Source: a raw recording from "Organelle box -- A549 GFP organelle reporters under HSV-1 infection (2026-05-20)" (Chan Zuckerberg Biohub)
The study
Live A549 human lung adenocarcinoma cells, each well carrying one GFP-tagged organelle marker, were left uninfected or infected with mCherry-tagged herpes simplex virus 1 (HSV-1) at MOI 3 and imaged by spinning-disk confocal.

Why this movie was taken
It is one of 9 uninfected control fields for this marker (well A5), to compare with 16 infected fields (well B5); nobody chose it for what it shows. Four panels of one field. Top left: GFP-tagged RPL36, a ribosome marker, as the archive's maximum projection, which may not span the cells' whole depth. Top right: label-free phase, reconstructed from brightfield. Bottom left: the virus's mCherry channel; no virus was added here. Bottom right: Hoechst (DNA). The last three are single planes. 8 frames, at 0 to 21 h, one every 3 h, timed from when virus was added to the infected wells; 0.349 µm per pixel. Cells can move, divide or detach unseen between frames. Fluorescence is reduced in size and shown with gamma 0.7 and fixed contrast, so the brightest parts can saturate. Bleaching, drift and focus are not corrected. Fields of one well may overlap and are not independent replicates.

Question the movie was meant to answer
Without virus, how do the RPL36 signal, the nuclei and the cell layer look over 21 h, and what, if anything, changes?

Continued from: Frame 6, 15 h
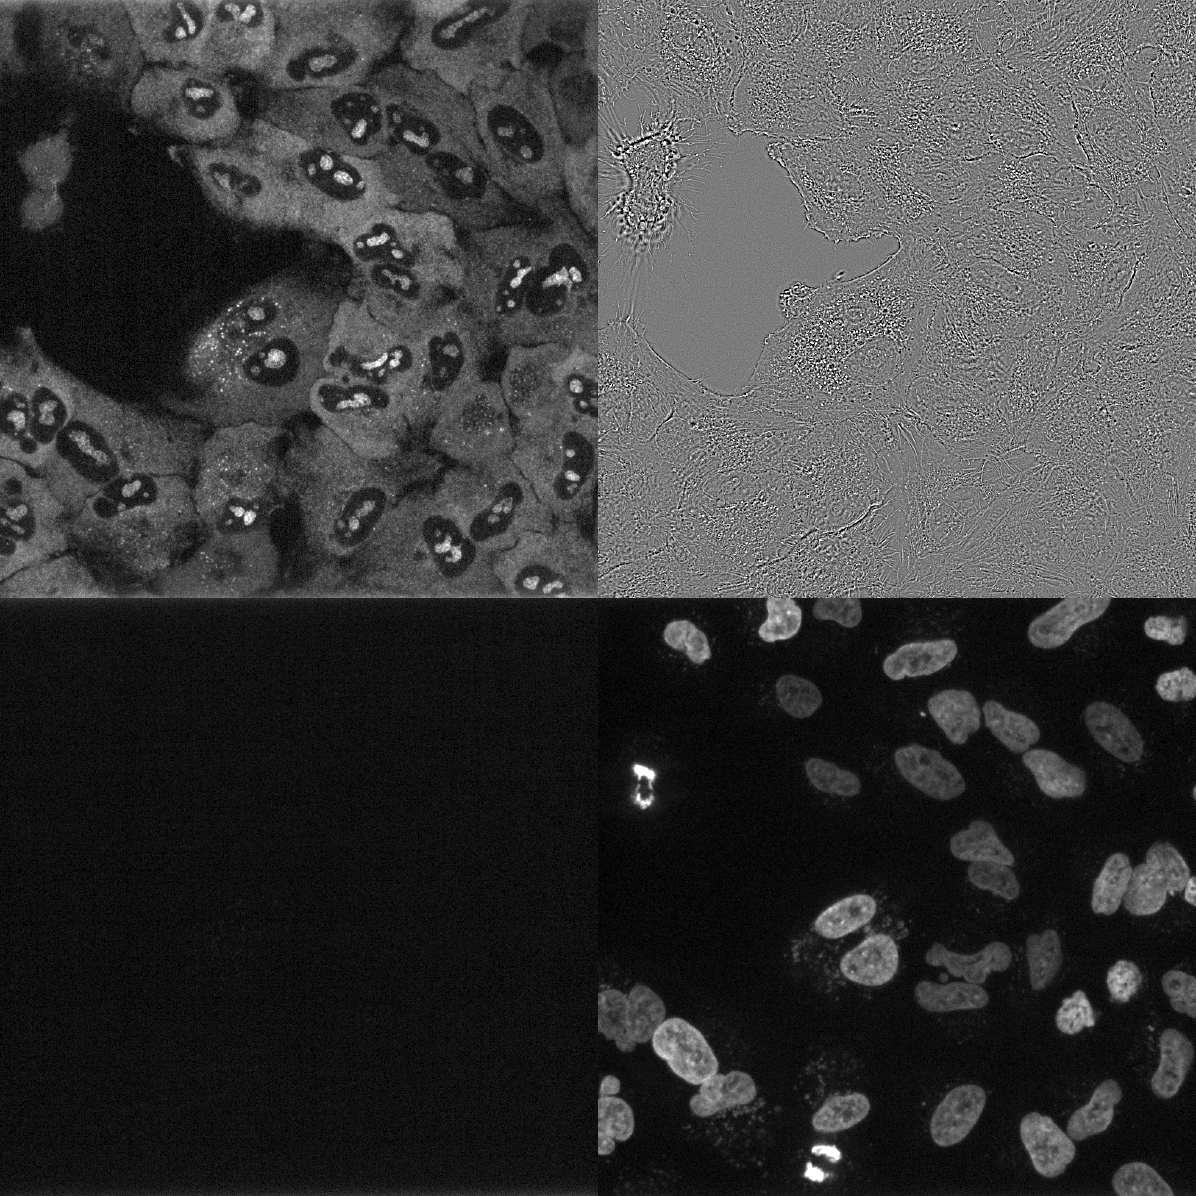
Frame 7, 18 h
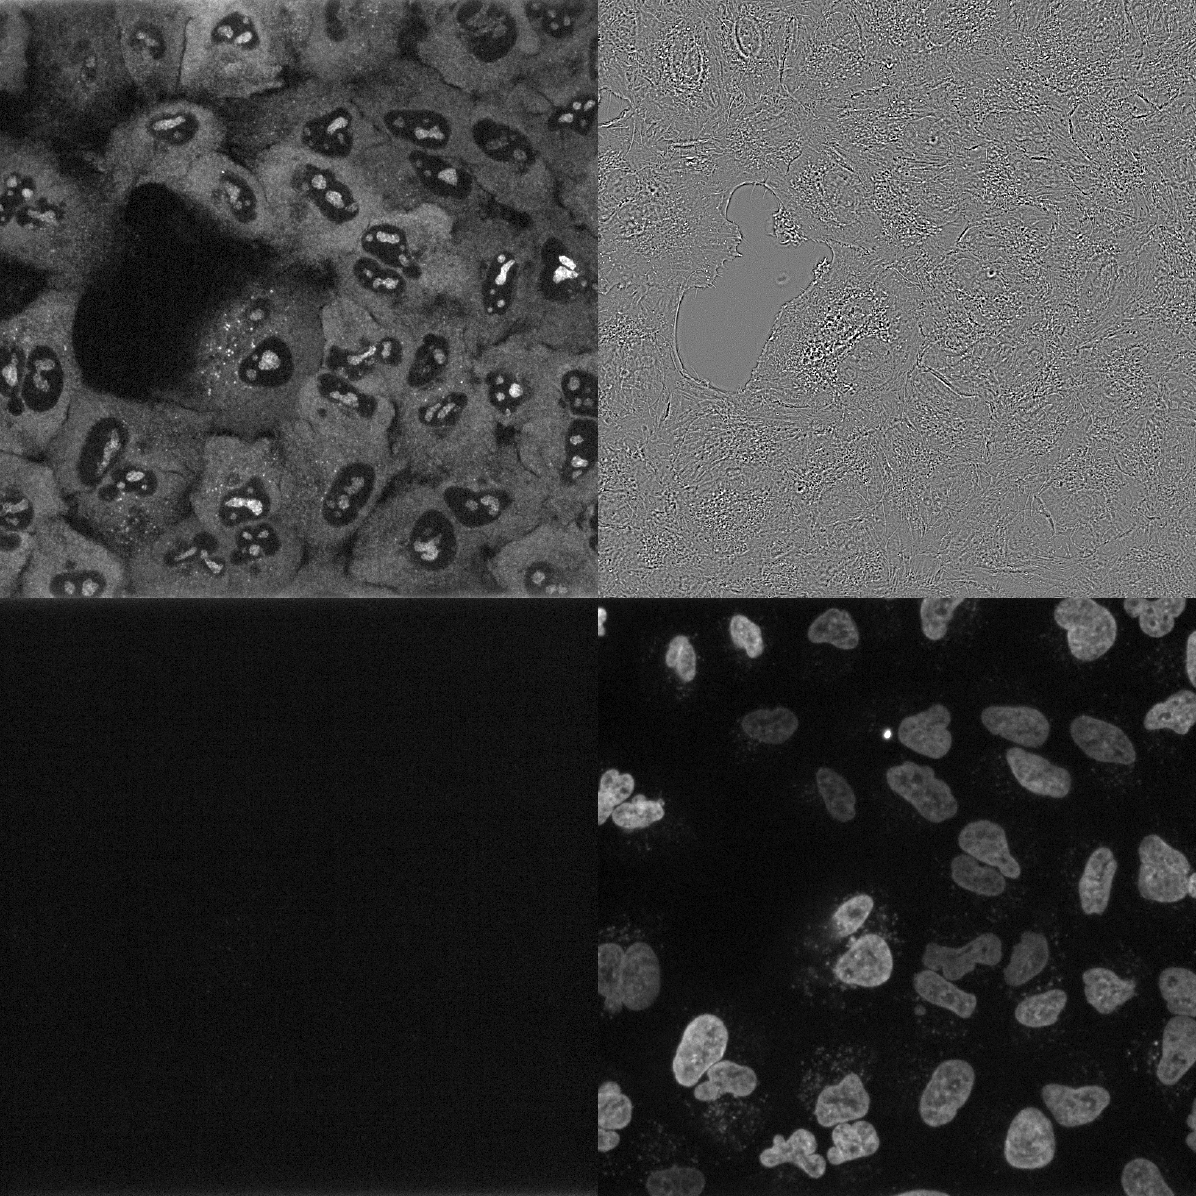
The anaphase cells have completed mitosis and rebuilt their nucleolar compartment. At the field edge beside the gap, the bright-nucleus cell has left two adjoining, lobed nuclei with several small nucleoli. The lower-edge anaphase has likewise given two nuclei with distinct nucleoli; one is strongly lobed. The chromatin bridges suspected at 15 h are not resolved now, so their fate is unknown. Right of centre, the coarse-textured pair has smoothed, now excludes RPL36 and carries large nucleoli, strengthening the early-G1 reading.

Spreading is probably what has shrunk the gap to under half its former bare area. Flattened RPL36-filled cytoplasm now covers the side where the mother cell had rounded, and cells enclose the remaining space. The small cell's likely daughters form its upper rim, each with an elongated nucleolus.

The paired nuclei are becoming unequal. One has lost about a third of its Hoechst outline and RPL36 exclusion over it is nearly gone, while its partner is unchanged. It may be rising out of the imaged plane beneath or above cytoplasm, or shrinking.

A tiny, intense Hoechst body beside one nucleus has no RPL36 counterpart; a fainter speck lay beside what seems to be the same nucleus at 15 h. It could be a DNA fragment or debris. No mitotic figure is evident, and mCherry remains empty apart from faint granules.

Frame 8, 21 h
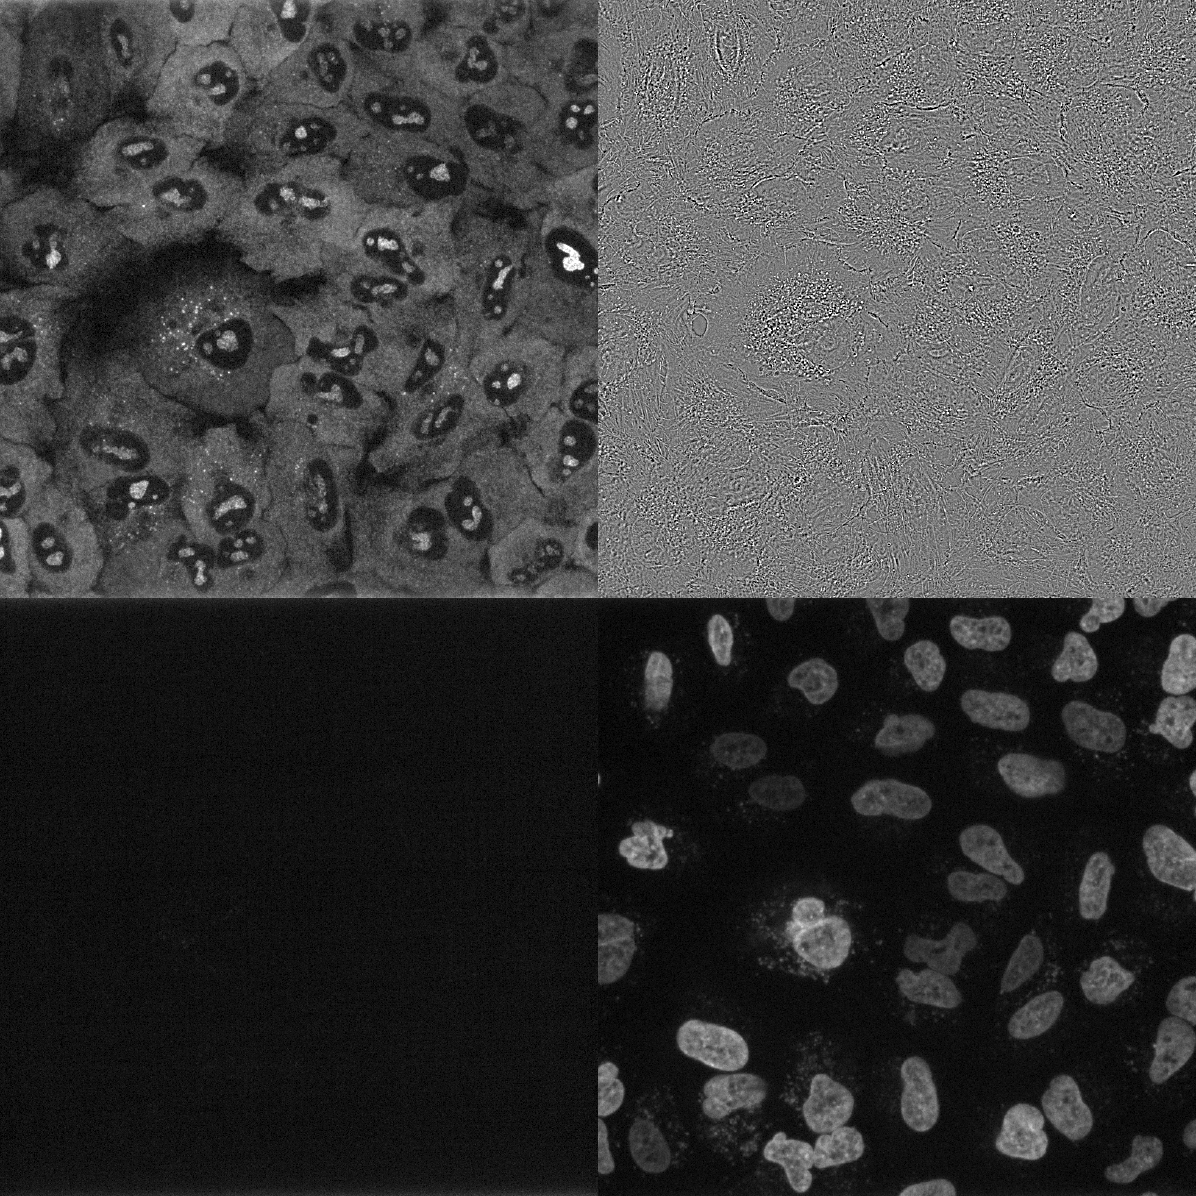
The cells around the gap have spread and crawled into it, so the layer is now nearly continuous. The paired-nuclei cell has shifted its larger nucleus about 16 µm into the former opening and surrounded it with a broad, rounded lamella. Both of the small cell's likely daughters have moved in as well. A smooth oval of about 5 by 7 µm in phase is probably the last sharply bounded bare patch; the faint RPL36 around it probably comes from very thin cytoplasm.

The smaller of the paired nuclei now touches or overlaps its partner. Its Hoechst outline is much reduced, and no RPL36-dark zone or clear nucleolus can be assigned to it. It may have tipped out of the layer, so that cytoplasm fills its projection, or it may be shrinking or losing its barrier to ribosomes. The cell's dense phase granules and puncta are gathered around the nuclei, fitting a lysosome-rich perinuclear region, without a clear rise in their number.

One bright-nucleus daughter remains strongly lobed with a small bud; its sister has probably left the field. The intense Hoechst body is gone from this plane, so it was either loose debris or has moved or been cleared. No mitotic figure is evident. Across 21 h, RPL36 lost its nucleolar pattern around division and then regained it, this odd nucleus being the exception, while mCherry stayed empty apart from faint granules: virus-free cells proliferated, migrated and kept building ribosomes.

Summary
These A549 cells kept assembling ribosomes while they divided and crawled. RPL36 concentrates in nucleoli, where it is known to join 60S subunits, and fills the cytoplasm with ribosomes; interphase nucleoplasm mostly stays dark. Mitosis briefly dissolves this arrangement. Two mitotic cells at 3 h had RPL36 spread evenly with no nucleolus, and by 6 h each had two probable daughters with nucleoli. Three other divisions were probably completed between 0 and 3 h, at least three between 9 and 12 h, and two anaphases at 15 h gave pairs of interphase nuclei with nucleoli by 18 h. The cycle fits mitotic arrest of rRNA transcription and nuclear envelope breakdown, known from other work [PMC4449194] but not measured here.

Visible nuclei rose from roughly 27 to nearly 50, by division plus traffic across the field edges. The large gap covered about 7,800 µm² at 0 and 3 h and shrank to about half by 9–12 h, although one bordering cell crawled back and forth. Closure stalled at 15 h, when that cell rounded to divide. Spreading and migration then cut the gap to about 1,500 µm² at 18 h and left only a sliver at 21 h.

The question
Without virus, RPL36 keeps its nucleolar and cytoplasmic pattern in interphase cells throughout and changes mainly around mitosis (3 and 15 h) and in early G1 (12 and 15 h). One nucleus of a granule-rich cell is an exception, losing its dark zone from 15 h. Nuclei become more numerous, and many stay lobed. The layer fills in, with no clear cell death. mCherry stays essentially empty; the only hint of signal is faint granules in that cell, seen in all three fluorescence channels and so probably autofluorescence.

The movie answers clearly for pattern, proliferation and layer closure. It answers only partly for RPL36 amount, since bleaching and focus are uncorrected and bright nucleoli may saturate, and for individual lineages, since most divisions fall between frames. This is one field of one well; effects of HSV-1 need the infected fields.

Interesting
1. Faulty chromosome segregation. The 15 h anaphase beside the gap has chromatin strands between its masses, and its remaining daughter is lobed with a bud at 21 h. This could reflect bridges or lagging chromosomes, and Hoechst illumination, reported to be phototoxic in time-lapse work [PMC10509460], might contribute. Moderately sure. Test: H2B imaging every few minutes without Hoechst, with centromere and lamin staining.

2. A granule-rich, apparently binucleate cell whose nuclei diverge. They are alike until 9 h. Then one nucleus loses RPL36 exclusion, its Hoechst outline shrinks, and by 21 h its nucleolus cannot be found. Its Hoechst puncta roughly doubled between 6 and 9 h, but the RPL36-channel puncta did not build up. The nucleus may be tilting out of plane, shrinking or leaking; the cell could be senescent or polyploid. The change is fairly sure, its cause a guess. Test: Hoechst z-stacks with membrane, lamin and lysosome markers, an imported nuclear reporter, SA-β-gal, p21 and EdU.

3. Staged nucleolar rebuilding. Coarse, newly divided nuclei at 12 and 15 h have fine RPL36 foci and weak exclusion; 3 h later they exclude RPL36 and carry large nucleoli. Foci may be prenucleolar bodies, cytoplasmic nucleolus-derived foci [PMC3347620], or other puncta in projection. The sequence is moderately sure, focus identity uncertain. Test: z-stacks with NPM1, fibrillarin and a nuclear-envelope marker, plus Pol I inhibition.

